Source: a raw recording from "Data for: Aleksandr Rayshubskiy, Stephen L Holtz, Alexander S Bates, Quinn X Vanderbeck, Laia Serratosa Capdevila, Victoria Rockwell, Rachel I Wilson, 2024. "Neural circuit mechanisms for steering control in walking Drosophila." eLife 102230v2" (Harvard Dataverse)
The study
The paper concerns steering control in walking Drosophila. This part of the deposit holds 177 volumetric two-photon trials of the central complex, from four experimental and four control flies. File labels suggest GCaMP6f in E-PG compass neurons and the ATP-gated channel P2X2 in P-EN1 neurons, with controls lacking the P-EN1 driver; this is inferred.

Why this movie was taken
It is one of the repeated trials in which puffs, presumably of ATP, were meant to activate P-EN1 neurons while E-PG calcium was imaged. The fly is alive, inferred to be tethered on a ball. Top: green is channel 1 (inferred GCaMP6f), magenta the red detector (source unknown). Bottom: green dF/F of the same field, black-red-yellow-white for 0 to 4.2, relative to each pixel's 20th percentile. 250 frames, 0.2421 s each, 0 to 60.5 s. Inferred puffs at 10.8, 24.3, 34.5, 49.2 and 58.3 s; substance, dose and site unrecorded. Each frame averages 3 volumes of 16 planes (nominal step 4 µm), so depths overlap. Smoothed, no motion correction: brain movement can change dF/F. Neuropil unnamed (possibly ellipsoid body), orientation and scale unknown; walking not shown.

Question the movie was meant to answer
Does the level or location of the green calcium signal change over the trial, and is any change related in time to the puffs?

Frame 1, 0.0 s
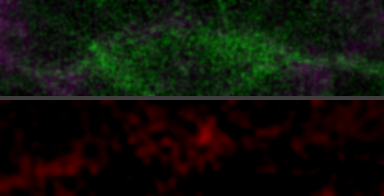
The E-PG neurons, presumably the cells carrying GCaMP6f here, form the fly's heading compass. In other work, their arbors tile the ellipsoid body in wedges, and recurrent excitation with broad inhibition keeps one group active as a calcium "bump" that tracks heading. E-PGs excite P-EN neurons in the protocerebral bridge. P-EN1 cells, which also carry turning signals, project back to the ellipsoid body with an offset, so stronger drive on one side pushes the bump around as the fly turns. If P-EN1 cells express P2X2 as inferred, puffed ATP should open this cation channel and depolarise them, and E-PG calcium would report whether the compass is pushed to a new position.

The first inferred puff is almost 11 s away, so this is unstimulated activity. GCaMP fluorescence fills a broad, arched neuropil, possibly the ellipsoid body, but that mostly outlines where the E-PG arbors lie. Relative to their own low baseline, the arbors are only weakly active: a small central patch is modestly raised, with fainter, scattered signal toward one side. The patch may be a weak bump, but noise or brain movement could produce it too, and a single frame with overlapping depths cannot assign it a heading.

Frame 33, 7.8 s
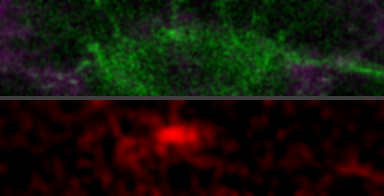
E-PG activity strengthened and changed position before any puff, so this change comes from the fly's own circuit or from brain movement, not from stimulating P-EN1. The weak central patch at the start became a brief bump between the middle and one flank at 0.5-0.7 s, then faded; from about 1.2 s to 4.6 s the arbors showed almost no local rise. By 5.1 s a clear band of GCaMP signal had appeared along the upper arch, from its middle into the other flank. It peaked near 5.3 s, had moved back to span the middle and the first flank by 6.6 s, and is now concentrated at the middle, with a fainter tail on that first side.

This probably is a compass bump shifting as the fly turns; in other work bump amplitude also grows with turning speed (PMC5440168). Walking is not shown here, so neither link can be tested. The arch's outer edges stay in place, which argues against large sideways motion, and thin processes above the middle brightened along with the arch below them, so they are probably E-PG neurites. Later puff responses must exceed this spontaneous wandering.

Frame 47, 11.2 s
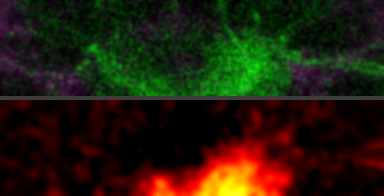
The E-PG population has abruptly changed which arbors are active, and by much more than its earlier wandering. Before the puff, the weak bump slid from the middle of the arch into the flank where its tail lay, nearly faded at 9.0 s, recovered there at 9.7-9.9 s, then persisted faintly through 10.7 s. At 10.9 s, within about 0.3 s of the inferred puff, a faint rise spread along the lower edge on both sides of the midline. At 11.2 s GCaMP signal surges in the opposite flank and along that lower edge, while the previously active flank and upper arch fall quiet.

This fits ATP-driven P-EN1 cells exciting a new set of E-PGs, with the compass's broad inhibition silencing the old one. In other work, stimulating P-ENs locally in the bridge displaced the bump. A fast turn remains possible. Puff-induced brain movement is a poor explanation, because the outer landmarks shift little and the red-detector pattern outside the neuropil does not change. The active zone runs off the field, so its true peak may be unseen. One response cannot prove causation; later puffs and controls must test it.

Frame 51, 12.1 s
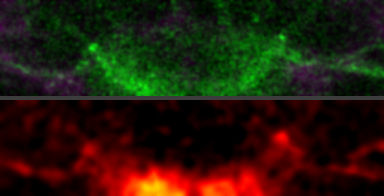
The E-PG activity peak did not settle where it jumped after the puff; within about a second it moved along the lower neuropil, past the midline. The newly active flank strengthened until 11.4 s, then its upper part faded while lower arbors across the midline brightened. Two peaks coexisted by 11.9 s, and at 12.1 s the far one is stronger. The upper arch stayed quiet throughout.

This suggests a bump still travelling, probably driven by continuing P-EN1 activity, the fly's own turning or recovery after the puff. The overlap could be GCaMP6f's slow decay in cells already falling silent, or two E-PG groups briefly competing. The cropped lower edge hides the full path.

Small spots at both corners and fibres on both sides also rose, including the upper branch of a forked lateral fibre. They rise with the lower neuropil while the red-detector pattern stays unchanged, so they are probably neurites carrying the same E-PG activity rather than structures brought into view by movement.

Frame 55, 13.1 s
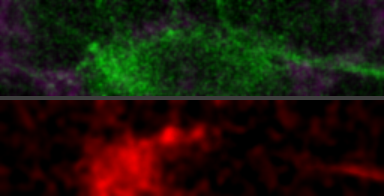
The E-PG population has resolved into a single bump, which climbed out of the lower neuropil into the flank that was faintly active before the puff. The weaker peak across the midline was fading at 12.4 s and largely gone by 12.6 s. By then one compact group filled this flank, and it held there through 12.9 s. That fits E-PG groups competing through broad inhibition until one wins, or GCaMP6f finally decaying in cells already silent.

The bump has therefore roughly returned to its pre-puff side about 2 s after the jump. In other work, walking flies that are virtually rotated away from a chosen heading turn back to it (PMC12714015). A displaced bump could prompt a similar turn here, but without walking data a passive relaxation fits equally well.

By 13.1 s the flank had dimmed sharply, while two spots appeared on the upper arch, so the bump may be weakening and edging upward. The corner spot above the far flank faded with the activity beneath it, as a neurite of those cells would.

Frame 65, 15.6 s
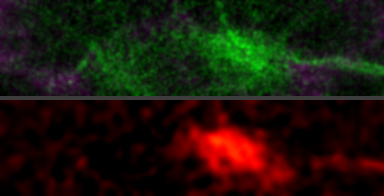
The E-PG bump left the flank it had returned to, crossed the upper arch and is now strongly active on the opposite shoulder, with no new puff. By 13.6 s the first flank had fallen quiet and the arch's middle was active. That supports the upward drift suspected at 13.1 s, although the bump then weakened, almost fading at 14.8 s. A faint band just past the midline at 15.1 s gave way by 15.6 s to a strong, compact group.

Passing activity between neighbouring E-PG groups is what P-EN cells normally do during turns, so the fly probably turned, with the late surge perhaps marking faster movement. The return to the pre-puff side was therefore not a lasting reset. Unlike this crossing, the puff-linked jump showed no progression over the arch, but this late surge shows that sudden brightening alone is not evidence of stimulation.

The lateral fibre dimmed as the bump faded at 14.3-14.8 s and brightened again with the shoulder at 15.6 s, so it probably carries E-PG activity.

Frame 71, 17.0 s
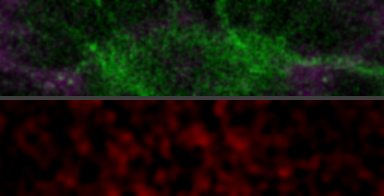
The E-PG bump peaked on the shoulder it had reached, then edged back toward the midline and collapsed, again without a puff. The active group was strongest at 15.8-16.0 s. By 16.5 s the shoulder had dimmed and a weaker band lay along the upper arch, nearer the middle; at 17.0 s only faint, scattered signal remains. Fluorescence in both flanks now mostly outlines the resting arbors.

Most of the shoulder's fall took about half a second, close to GCaMP6f's decay, so firing there probably dropped abruptly around 16 s. The fly may have turned slightly back and then slowed or stopped, since in other work bump amplitude falls with turning speed (PMC5440168). The retreat was away from the cropped edge, so escape from the field is less likely.

The processes above the arch and the lateral fibre dimmed along with the bump, as expected of neurites carrying its activity, and the red-detector pattern did not change, so a depth shift is not needed to explain the collapse.

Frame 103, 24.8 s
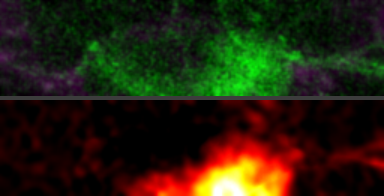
The E-PG population has again shifted suddenly to the same flank and lower neuropil as after the first puff, now about 0.5 s after the second. Beforehand, the collapsed bump partly re-formed by 18.2 s at the middle of the upper arch and stayed weak there, at times tailing into the other flank, perhaps because the fly was turning little. At 23.8 s it moved into that other flank, and by 24.3 s it was edging back toward the midline. At 24.5 s, just after the puff, the recruited flank and lower neuropil rose together. By 24.8 s the upper arch is silent, while activity peaks low and extends past the midline.

Both puffs met a bump on the far side and left activity in one zone. That suits a fixed set of P-EN1 cells driving particular E-PGs, but two such similar starts cannot rule out a shift of fixed size. Raw GCaMP fluorescence more than triples in the recruited zone while the red-detector pattern stays put, which argues against movement. Repetition at the same delay strengthens the link to the puff, but the peak again reaches the cropped edge, and controls remain necessary.

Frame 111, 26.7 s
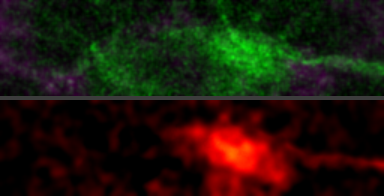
The puff-linked E-PG response reached its plateau at 25.0 s, about 0.6 s after the inferred puff, stayed strong through 25.5 s, then waned; the lower neuropil exceeds the dF/F scale at this stage, so its exact peak is hidden. By 26.5 s activity had left the lower neuropil, and a weaker, compact group occupied the same flank. It has now brightened slightly and shifted toward the upper shoulder, with a faint tail along the arch.

The likely sequence is that P-EN1 drive fades, the recruited E-PGs quiet, and the recurrent network re-forms a bump nearby. After the first puff activity instead crossed the midline to the other flank. Both puffs met a bump on that far side, so the starting position alone does not set the later path; the fly's turning, or the strength of the drive, could decide it.

Between 26.0 and 26.5 s the near corner spot faded while the upper arch and a process above it reappeared. Release from inhibition could restore the arch, and the spot and process probably follow the E-PG groups they serve, since the red-detector pattern does not change.

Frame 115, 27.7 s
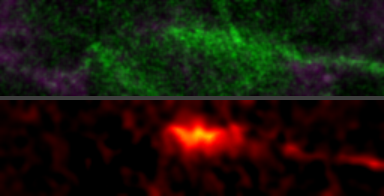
The E-PG bump slid continuously out of the flank and along the upper arch, coming close to the midline. Activity spread toward the middle while the trailing flank faded, strengthened through 27.2-27.5 s, then narrowed and dimmed slightly by 27.7 s, about 3.4 s after the inferred puff. Neighbouring E-PG groups thus took over in sequence, as when P-EN cells shift the bump during turning, whereas the puff response had filled the flank and lower neuropil at once.

The bump spent most of the six seconds before the puff near this midline position, although at the puff itself it lay on the far shoulder, so the recovery has not yet retraced its last step. A corrective turn by the fly could explain the return, but so could passive recovery, a persistent visual cue if one was present, or chance.

The lateral fibre and the process above the arch brightened while the shoulder was active, and the fibre stayed raised as activity moved onto the upper arch. They probably carry activity of those upper E-PG groups rather than of the flank.

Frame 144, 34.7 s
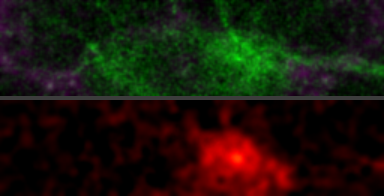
The E-PG population has become active in the flank recruited by the first two puffs, about 0.2 s after the third inferred puff. Beforehand the bump wandered without stimulation: strongest near the midline at 29.4 s, it drifted slightly into the opposite half by 31.1 s, returned toward the middle, and by 33.5 s had faded to a weak band reaching toward this shoulder. By 34.3-34.5 s it had almost vanished, leaving at most a faint trace in the opposite half. Slow turning, then less walking, could explain that.

Activity now fills a broad patch of the flank and lower neuropil, as expected if P-EN1 cells again drive the same E-PGs. There was almost no bump left to displace, so this rise is new activity rather than a shift of an existing group. The response is still modest, probably because GCaMP6f is only beginning to rise. This flank was quiet in the two preceding frames, so the onset falls within about 0.3 s of the puff, as it did for the first two.

Thin processes above the arch brighten next to whichever group is active, first near the midline and now over this flank, so they probably are E-PG neurites.

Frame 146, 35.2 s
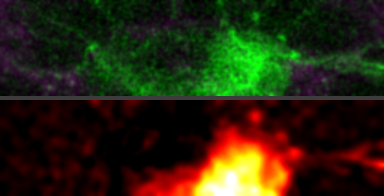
The third puff has now recruited the E-PG population strongly, in the same flank and lower neuropil as the first two. Most of the rise came between 34.7 and 35.0 s; by 35.2 s, about 0.7 s after the inferred puff, activity peaks at the cropped lower edge with a weaker tail past the midline, while the middle of the upper arch is silent. The similar timing and end zone favour a fixed set of P-EN1 cells driving particular E-PGs: the first two puffs met a bump on the far side and this one met almost none, yet all three landed together. That is hard to explain as a fixed-size shift of an existing bump. Broad inhibition may keep the other groups silent.

Activity filled the flank before its peak moved lower, as in the first frame after the second puff. Staggered recruitment, or a fast turn, could explain the spread.

Small spots along the flank's outer margin and the upper branch of the lateral fibre brighten as the process nearer the midline stays dim. They are probably neurites of the newly active E-PGs.

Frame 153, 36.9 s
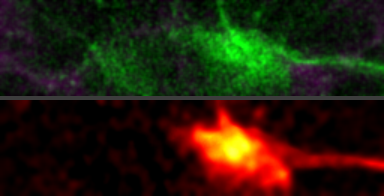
The third puff's E-PG response outlasted its first surge, then moved out of the lower neuropil. Activity stayed strongest at the cropped lower edge through 36.0 s, about 1.5 s after the inferred puff, while the upper arch remained silent. The flank itself had begun to dim by 36.0 s, but by 36.4 s the tail past the midline had gone and a compact group filled the same flank more strongly than before. It rose higher by 36.7 s, then dimmed as weaker activity reached along the arch toward the midline.

The second puff produced a similar climb at nearly the same delay, as expected if P-EN1 drive wanes and the recurrent network re-forms a bump nearby. The flank's recovery is too strong to be GCaMP6f decay alone, although a bump that had swung partly below the field and then returned would look the same.

As the peak rose, the lateral fibre changed from a fork to a single strand, the outer-margin spots faded and the process nearer the midline reappeared. Each change fits neurites of the groups losing and gaining activity, and the red-detector pattern stays constant, so a depth shift is unlikely to produce the climb.

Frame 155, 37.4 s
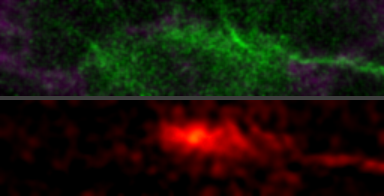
The E-PG bump is weakening as it reaches the upper arch near the midline, about 2.9 s after the third inferred puff. Most of the apparent shift is loss of activity behind it. The strong group in the flank and shoulder fell sharply by 37.2 s and was nearly gone by 37.4 s, while arbors nearer the midline gained only a little, leaving a modest peak there. Firing in the flank probably dropped and GCaMP6f decayed, with neighbouring E-PGs taking over weakly; after the second puff, the bump instead strengthened as it travelled.

Almost no bump existed when this puff came, so the return cannot be a simple restoration of the activity it interrupted. It could reflect a heading estimate held outside the visible E-PG signal, a corrective turn, or a common relaxation path over the arch after strong drive. The bump also visited the midline often without puffs, so a return there is weak evidence for any of these.

The process above the arch changed from an upright strand to a sharp oblique one and the lateral fibre dimmed as the shoulder lost activity. The red-detector pattern gives no sign that the brain moved in depth.

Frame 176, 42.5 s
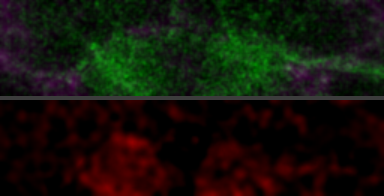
The E-PG bump recovered at the midline, wandered, and then gave way to weak activity in both flanks, all without a puff. The weakening I described at 37.4 s was brief: the midline group strengthened by 38.4 s, narrowed by 39.1 s, and faded to a weak band leaning away from the puff-recruited flank by 40.8 s. By 41.8 s it had re-formed across the arch toward that flank's shoulder. This is probably network-held heading activity shifting with small turns, with its strength perhaps following walking.

By 42.5 s the upper arch is silent, while diffuse activity fills both flanks down to the cropped edge. A bump swinging through the unseen lower neuropil could do this, but such weak, two-sided signal is not a clear bump, and the visible lower neuropil remains far below its puff responses. The process above the arch and the lateral fibre dimmed together with the arch, as neurites of those E-PGs would. Because no puff preceded this, silence of the upper arch alone cannot identify P-EN1-driven inhibition.

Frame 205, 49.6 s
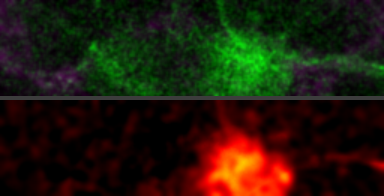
The E-PG population has surged a fourth time in the same flank, now about 0.4 s after the fourth inferred puff. Beforehand the bump re-formed weakly, strengthened by 44.9 s from the midline into that flank, moved across the midline toward the other shoulder by 46.2 s, and was faint there and along the arch through 48.4 s. It then strengthened near the midline at 48.6 s and slid on to the shoulder of the recruited flank by 49.1 s, before the puff.

The puff therefore met a moderate bump already heading into the flank that now dominates. Part of the change in position was spontaneous, but the several-fold rise and the new peak low in the flank came only after the puff. A displacement as large as after the first two puffs would have carried the bump well past this zone, so the common landing favours fixed P-EN1 input over a fixed-size shift.

Activity peaks within the flank, with a secondary peak at its outer margin and almost none past the midline; after the third puff the flank also filled first, so this may be an early stage. The process above the shoulder was visible before the surge, consistent with the bump already being there.

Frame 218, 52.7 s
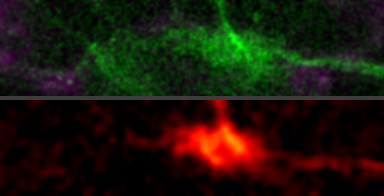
The fourth puff's E-PG response ran through much the same sequence as the second and third. As suspected, the flank at 49.6 s was an early stage: activity then spread to the cropped lower edge, with a tail past the midline, and was at its strongest by 50.3-50.5 s, about 1 s after the inferred puff, where it exceeds the dF/F scale. It had clearly weakened by 51.0 s, yet a strong compact group occupied the flank by 51.5-51.8 s, then dimmed and moved to the shoulder and upper arch by 52.7 s. This second rise, like the one after the third puff, suggests that the recurrent network rebuilt a bump as P-EN1 drive waned, rather than GCaMP6f simply decaying. A bump returning from below the cropped edge could look the same.

The bump was already on this shoulder when the puff came, so passing back through it may be recovery of the earlier position, a continuing turn, or a relaxation path shared by the second to fourth responses.

Between 51.0 and 51.8 s the outer-margin spots and the fork of the lateral fibre faded while the process above reappeared, as after the third puff. These neurites probably follow the shift from lower to upper E-PG groups.

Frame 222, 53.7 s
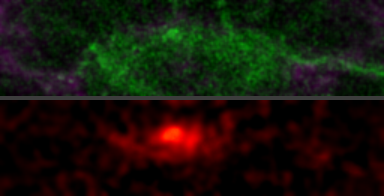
The E-PG bump strengthened slightly as it moved along the upper arch, then lost its shoulder part, leaving a small active group at or just past the midline about 4.5 s after the fourth inferred puff. Activity peaked at 53.0-53.2 s within the neuropil beside the oblique process, so that process alone did not create the peak. By 53.5 s the shoulder behind had lost most of its signal, while the midline group kept most of its strength and weak activity reached across the midline.

The shoulder's fall took about a quarter to half a second, near GCaMP6f's decay, so those E-PGs probably stopped firing abruptly as their neighbours carried on. A brief turn could cause this, and the overall loss of signal could mean a slowing fly. The bump has now travelled past the shoulder it held at the puff, so this is not simply a return to that position; it wanders this far unaided.

The oblique process and lateral fibre dimmed as the shoulder fell silent, as neurites of that group would.

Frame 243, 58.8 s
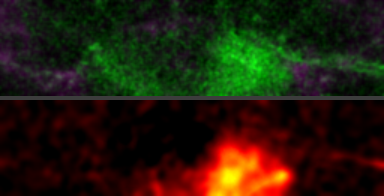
The fifth inferred puff has been followed by another jump of E-PG activity into the same flank, within about 0.5 s. The lean across the midline at 53.7 s reversed by 54.4 s, as activity spread back toward this flank's shoulder. The bump then weakened across the midline, nearly faded at 56.4 s, and re-formed as a moderate, compact group in the opposite flank by 57.6-57.8 s, perhaps through the fly's turning.

The puff thus met a bump on the far side, as the first two did. That group was still there, though weaker, at 58.3 s; at 58.6 s signal was faint and spread over both flanks, and now the old group is quiet and a strong new one reaches the cropped edge, with a secondary peak at the outer margin like the fourth response. Five similar landings, three from the far side, one with almost no bump and one from the recruited shoulder itself, favour fixed P-EN1 input, with broad inhibition silencing the old group where one existed.

The upper arch was already silent, so only the far flank's loss fits puff-linked suppression. A fast swing through the unseen lower neuropil remains possible between frames, and controls are still needed.

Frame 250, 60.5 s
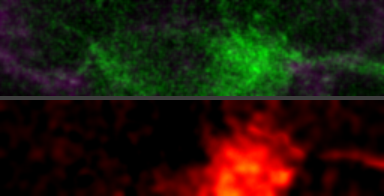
The fifth inferred puff drove the E-PG population to a strong peak in the recruited flank and lower neuropil, and the response then waned. Activity rose steeply by 59.0 s, with a weaker tail past the midline, and stayed at or above the top of the dF/F scale from 59.3 to 59.8 s, about 1.0-1.5 s after the puff. It fell sharply by 60.3 s, about as fast as GCaMP6f decays, so P-EN1 drive probably faded. By 60.5 s the lower edge has dimmed further while the upper flank has brightened slightly, perhaps the network beginning to rebuild a bump there, as after the second to fourth puffs.

The outer-margin spots and the fork of the lateral fibre faded with the lower neuropil, as after earlier puffs, which fits neurites of the waning group.

The trial ends before any return is visible. E-PG activity rose strongly after every puff and landed in one zone from varied starts, and outside the puff responses the visible lower neuropil of that zone stayed nearly silent. Controls must show whether P-EN1 is the cause.

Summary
E-PG neurons form the fly's compass: recurrent excitation and broad inhibition hold one active group, the bump, and P-EN cells shift it as the fly turns. Here E-PG activity was weak at 0.0 s, then wandered over the upper arch and flanks and changed strength unaided. For example, it was strong on one shoulder at 15.6 s, had nearly collapsed by 17.0 s, and was weak and two-sided at 42.5 s.

After each inferred puff, activity surged in one flank and the lower neuropil (11.2, 24.8, 34.7-35.2, 49.6 and 58.8 s). The bump lay on the far side before the first, second and fifth puffs, was almost absent before the third, and had already slid onto the recruited shoulder before the fourth. Responses reached half their peak about 0.3-0.4 s after the puff and peaked within about 0.6-1 s, while other arbors were mostly quiet. This fits puffed ATP driving a fixed set of P-EN1 cells, with inhibition silencing competing E-PGs. After the first puff, activity passed through the lower neuropil to the opposite flank by 12.6 s. After the second to fourth, it climbed the recruited flank and moved over the arch to near the midline (27.7, 37.4, 53.7 s). After the fifth, it was waning when recording ended at 60.5 s.

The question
Yes, E-PG calcium changed in both level and location, and the movie shows this clearly. The changes are related in time to the puffs: all five were followed at nearly the same delay by a strong rise in the same zone. Mean dF/F in the lower neuropil of that zone rose above 3 after every puff and never exceeded about 0.3 outside the puff responses. The change in activity pattern was larger than at shuffled puff times (about 1 in 100 shuffles matched it).

The cause is only partly answered. In two trials from one control fly, strong bumps came and went but the pattern did not change with the puffs, while one trial from another experimental fly showed a puff-linked change and a trial from a third was suggestive. This supports P-EN1 as the source, but it is few animals. Walking is unseen, the lower neuropil is cropped, and the strongest responses exceed the display range. Brain movement is an unlikely explanation, since the red-detector pattern outside the neuropil did not change during the responses.

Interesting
1. The landing zone was nearly the same whether the bump started on the far side, was almost absent, or was already on the recruited shoulder. That favours a fixed group of stimulated P-EN1 cells over a fixed-size push. Confidence is moderate: only five puffs, and the fourth bump was already moving toward the zone. Moving the pipette along the bridge while imaging the whole ring would test it.

2. The route back did not follow from the starting position. The first and second puffs both met a bump on the far side, yet activity left through the lower neuropil after the first and over the arch after the second. The first response was also the weakest. Turning or the strength of the drive could decide the route. Confidence is low; walking records and graded puffs would help.

3. After the third and fourth puffs the flank dimmed (36.0 and 51.0 s) and then strengthened again (36.4 and 51.5-51.8 s) as the lower neuropil fell silent. The network may rebuild its bump as P-EN1 input fades, or the bump may have swung below the field and returned. Confidence is moderate to low. Imaging the full ring together with P-EN1 calcium would separate these.

4. The bump collapsed without an immediately preceding puff around 16-17 s, nearly as fast as GCaMP6f decays, suggesting abrupt loss of firing. Confidence is moderate. Walking records and voltage imaging could show whether stopping causes it.

